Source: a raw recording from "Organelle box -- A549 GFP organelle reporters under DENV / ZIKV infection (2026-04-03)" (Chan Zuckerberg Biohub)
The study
Live A549 human lung adenocarcinoma cells, each well carrying one GFP-tagged organelle marker, were imaged in 3D every 6 hours on a spinning-disk confocal: two uninfected wells, one with Dengue virus and one with Zika virus per marker.

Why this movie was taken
It is one of 9 fields from the Dengue well (C5) for GOLGA2, in a collection covering six markers; nobody chose it for what it shows. Left: GFP-tagged GOLGA2, a Golgi marker, as the archive's maximum projection, which may not span the cells' whole depth; gamma 0.7, fixed contrast, the brightest parts can saturate. Right: label-free phase of the same field, one plane, reconstructed from brightfield. Four frames, at 0, 6, 12 and 18 h after the first; filming began a few hours after virus was added, dose not given. 0.352 µm per pixel. No channel reports which cells are infected. Cells can move, divide or detach unseen between frames. Bleaching, drift and focus are uncorrected. Fields of one well may overlap and are not independent replicates.

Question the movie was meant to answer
In a well given Dengue virus, do the Golgi marker's distribution and brightness and the cells' appearance change over 18 h, and do they differ from uninfected or Zika wells?

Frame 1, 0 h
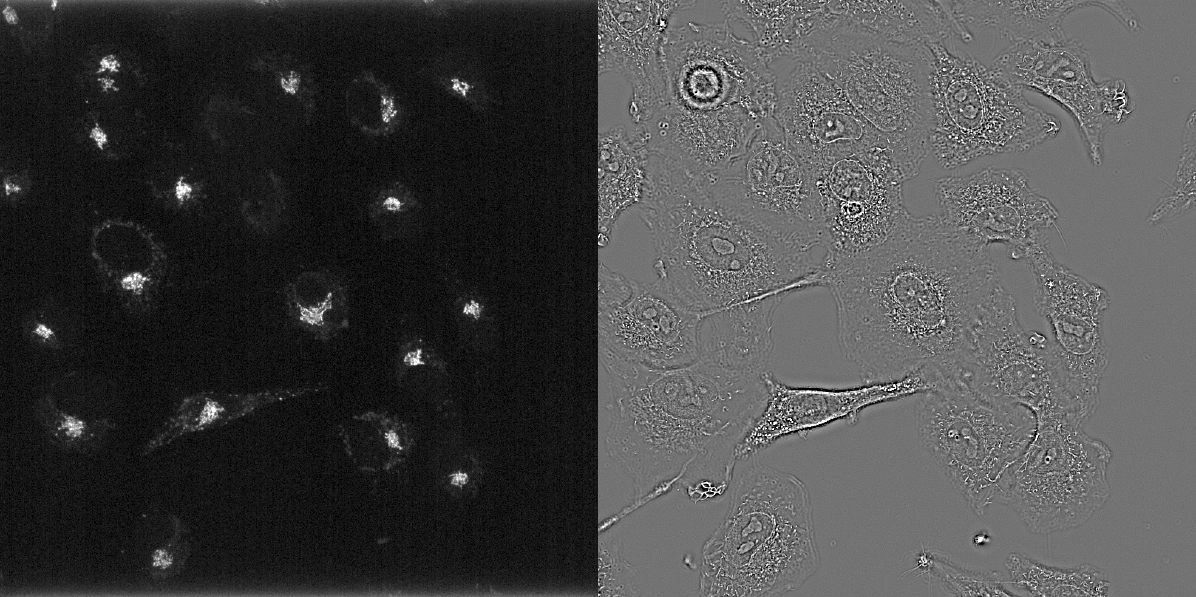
These A549 lung epithelial cells carry GFP-tagged GOLGA2 (GM130), a matrix protein on the cis-Golgi, the side that receives cargo from the ER. From other work, GOLGA2 helps tether incoming vesicles and link stacks into a ribbon, which dynein gathers along microtubules near the centrosome. Dengue depends on this pathway: its genome replicates on remodelled ER membranes, particles bud into the ER, and they pass through the Golgi, where glycans are trimmed and furin cleaves prM. The experiment asks whether infection disturbs that organization.

A few hours after virus addition, most cells keep a compact Golgi. GOLGA2 is concentrated in one bright patch beside the nucleus, drawn out into a ribbon along the nuclear edge in one central cell. Some cells also carry weaker signal and puncta around the nucleus, and the spindle-shaped cell has puncta along its processes; these are probably peripheral Golgi or ER-Golgi intermediates, or tagged protein outside the main ribbon. Two cells show only a faint perinuclear haze, perhaps from low expression or a Golgi outside the imaged depth. In phase, most cells are flat and spread, with clear nuclei and nucleoli. This variation cannot be assigned to Dengue, because infected cells are not marked; it is the baseline.

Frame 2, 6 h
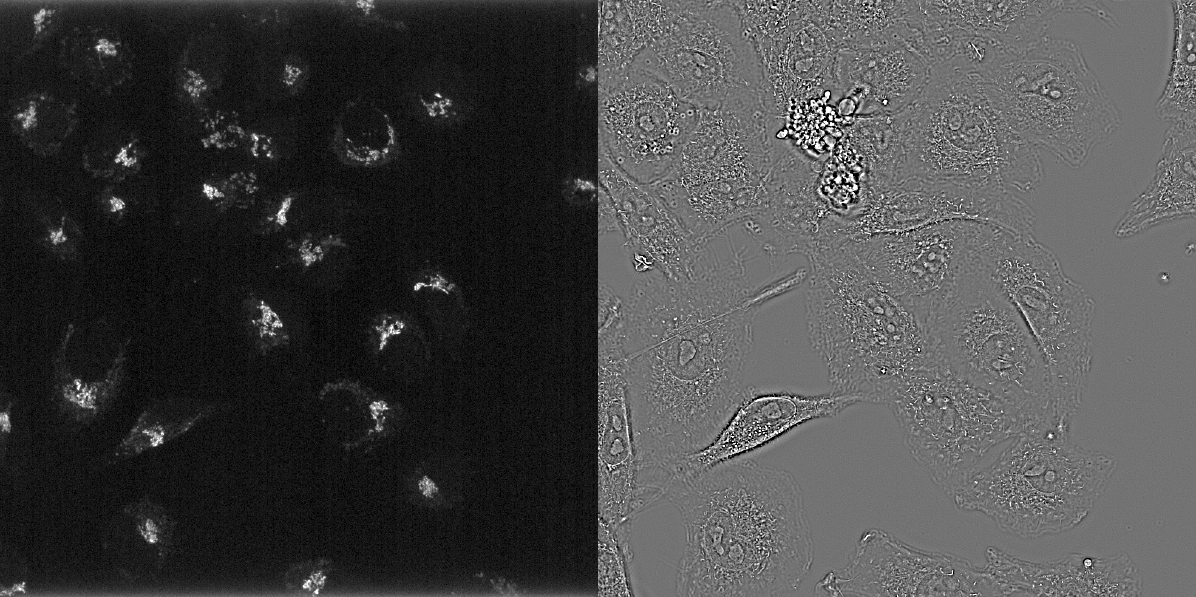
Two cells in the upper part of the sheet appear to be dying: phase shows neighbouring dark, granular, blebbed bodies where flat cells lay before, and GOLGA2 there is scattered into separate clumps and puncta. This looks like apoptosis. In other cells, caspases cut golgins and GRASP proteins and the ribbon falls apart. Dengue could be the trigger, but uninfected cultures also lose cells, and some of the signal may come from a neighbour lying beneath.

Most surviving cells still hold a juxtanuclear Golgi, so there is no culture-wide dispersal. In several, though, the patch is more open: the central cell's ribbon is now a looser cluster of elements, and an upper cell, probably the same one as before, has GOLGA2 spread in a crescent around its nucleus. Loosening could reflect altered ER-Golgi traffic, migration or the cell cycle. The spindle cell shortens, with fewer puncta in its processes, yet keeps its central Golgi.

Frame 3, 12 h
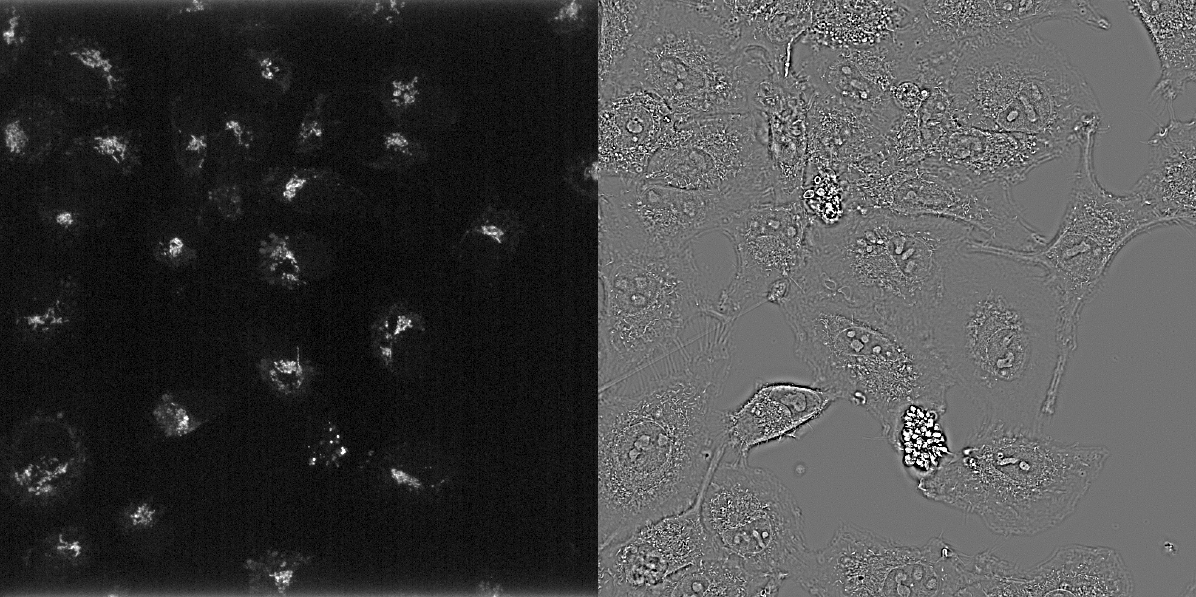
Cell loss continues one cell at a time, while Golgi loosening in the survivors remains partial. A new dark, blebbed body lies beside the lower right cell, probably where a cell held a juxtanuclear Golgi at 6 h. GOLGA2 there is now bright, separate round puncta, as expected if caspases cut golgins and the ribbon breaks into vesicle clusters. Of the two earlier dying bodies, one is gone, detached or engulfed, and the other retains only faint GOLGA2.

The central cell's Golgi now forms an open arc with one straight projection about 6 µm long, probably a membrane tubule drawn along a microtubule. Two neighbours have also spread or split their clusters. The upper crescent, if it is the same cell, is compact again, so loosening can reverse; this weakens a simple progressive-dispersal reading. One cell pushes long processes into open space yet keeps a compact Golgi. Without an infection marker, Dengue remains only one possible cause.

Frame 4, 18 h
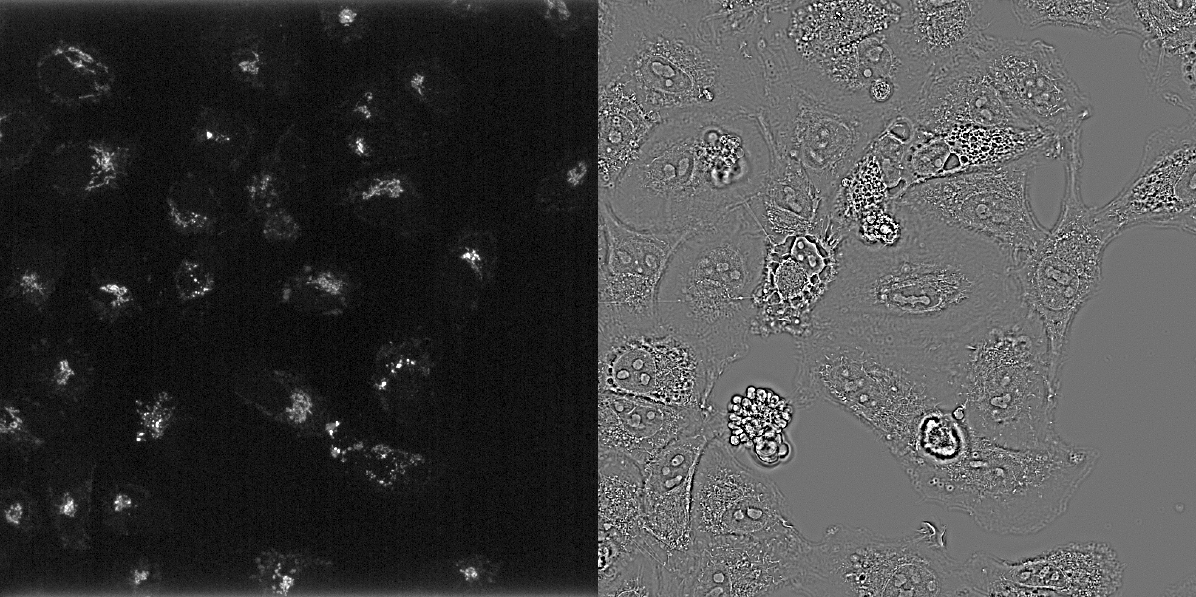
By 18 h more cells are dying or strained, and Golgi breakup reaches a cell that still looks alive. The spindle cell, drawn in at 12 h, has probably become the blebbed body in the lower left gap, where GOLGA2 lies in scattered puncta. Another blebbed body has appeared over a flat cell in the upper left, and dark granular bodies with weak GOLGA2 lie above the centre. The body beside the lower right cell has condensed, keeping a few bright clumps.

The lower right cell stays spread with visible nucleoli, which argues against mitosis, yet its compact strip has scattered around the nucleus. Its GOLGA2 radius doubles from about 3.3 to 7.1 µm with almost no change in total signal, so the marker is redistributed rather than lost. The flat cell above it, already split at 12 h, now has rounder, brighter puncta. Early caspase activity, disturbed ER-Golgi traffic or lost microtubule anchoring could do this.

Vacuolation is a separate change. A contracted cell left of centre has large vacuoles and round GOLGA2 puncta, perhaps early death, but a heavily vacuolated cell in the upper right and a coarsely vacuolated one at the left edge keep compact Golgi. Swollen compartments therefore do not require ribbon loss. The central cell's arc has closed into one rounded cluster without the projection, and many others remain compact. Nothing here marks infection, so Dengue remains only a possible cause.

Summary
GOLGA2 marks the cis-Golgi, which receives ER cargo and is normally gathered near the nucleus by microtubules and dynein. Dengue, known from other work to bud into the ER and mature through the Golgi, could disturb this traffic.

At 0 h most cells held one compact juxtanuclear Golgi, some with weaker perinuclear signal or puncta. By 6 h two upper cells had become blebbed bodies with scattered GOLGA2, probably apoptotic, while several survivors had looser ribbons. At 12 h another body with bright, separate GOLGA2 puncta lay beside the lower right cell, and the central cell's Golgi formed an arc with a straight projection. By 18 h the spindle cell had probably died, further blebbed or granular bodies had appeared, several cells were vacuolated, and two flat, living-looking cells had dispersed Golgi. The central cell's arc, however, had closed into one cluster. Cell loss was scattered and cumulative, while Golgi loosening was uneven and partly reversible.

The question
Golgi distribution changes in this field. The median radius of GOLGA2 clusters, dying cells included, rises from about 2.4 µm at 0 h to 3.2, 3.0 and 3.9 µm. In three uninfected fields it stays at 2.0–2.4 µm throughout. A second Dengue field rises to 3.0 µm at 12 h and falls back to 2.5 µm, and one Zika field drifts from 2.2 to 2.6 µm, so this field is the strongest case and Dengue is not clearly separated from Zika. Some uninfected cells also have scattered round puncta, including rounded, probably mitotic ones.

Cell appearance changes too. Blebbed bodies appear from 6 h; the Zika field has them as well, and uninfected fields have fewer. Vacuolated cells stand out by 18 h in both Dengue fields, but not clearly in the uninfected or Zika fields viewed. Peak GOLGA2 brightness falls by roughly 45% in the Dengue and Zika fields and by about 5–35% in the uninfected ones; bleaching, focus and spreading could contribute, so brightness alone is not evidence of infection.

Fields of one well are not independent, there is one well per virus, and no cell is marked as infected. The difference from uninfected cells is suggestive, and Dengue cannot be named as the cause. In other cell lines, Dengue and Zika dispersed GM130 by 48 h after infection [PMC8648732], so a partial change here is plausible.

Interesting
1. Golgi breakup beside a dying cell. At 18 h the two flat cells with dispersed GOLGA2 both lie beside the condensed body. In the lower one the signal radius doubles in 6 h with total signal unchanged, so Golgi elements scattered without loss of marker; the upper one was already split at 12 h. This could mean local viral spread, a bystander signal or chance. Confidence is high for dispersal, low for cause. Test by staining for Dengue NS3 or envelope protein and cleaved caspase-3, then measuring dispersal against distance from dead cells across fields.

2. Internal, reversible loosening. The central cell's Golgi keeps a radius of about 3.3–3.9 µm throughout, but gaps open inside it by 12 h and largely close by 18 h. This suggests remodelling within the juxtanuclear zone rather than irreversible dispersal. Confidence is moderate, limited by tracking across 6 h gaps. Test by imaging every few minutes with microtubule and infection reporters, including uninfected cells.

3. Vacuoles without ribbon loss. One contracted cell at 18 h has round GOLGA2 puncta, yet two other vacuolated cells keep compact Golgi, so vacuolation and Golgi breakup look separable. The vacuoles could be swollen ER, endosomes or macropinosomes; in other cells, Zika can cause ER-derived vacuolation [PMC6971992]. Confidence is high for vacuoles, low for their origin. Test with ER and lysosome markers, dextran uptake and viral staining.

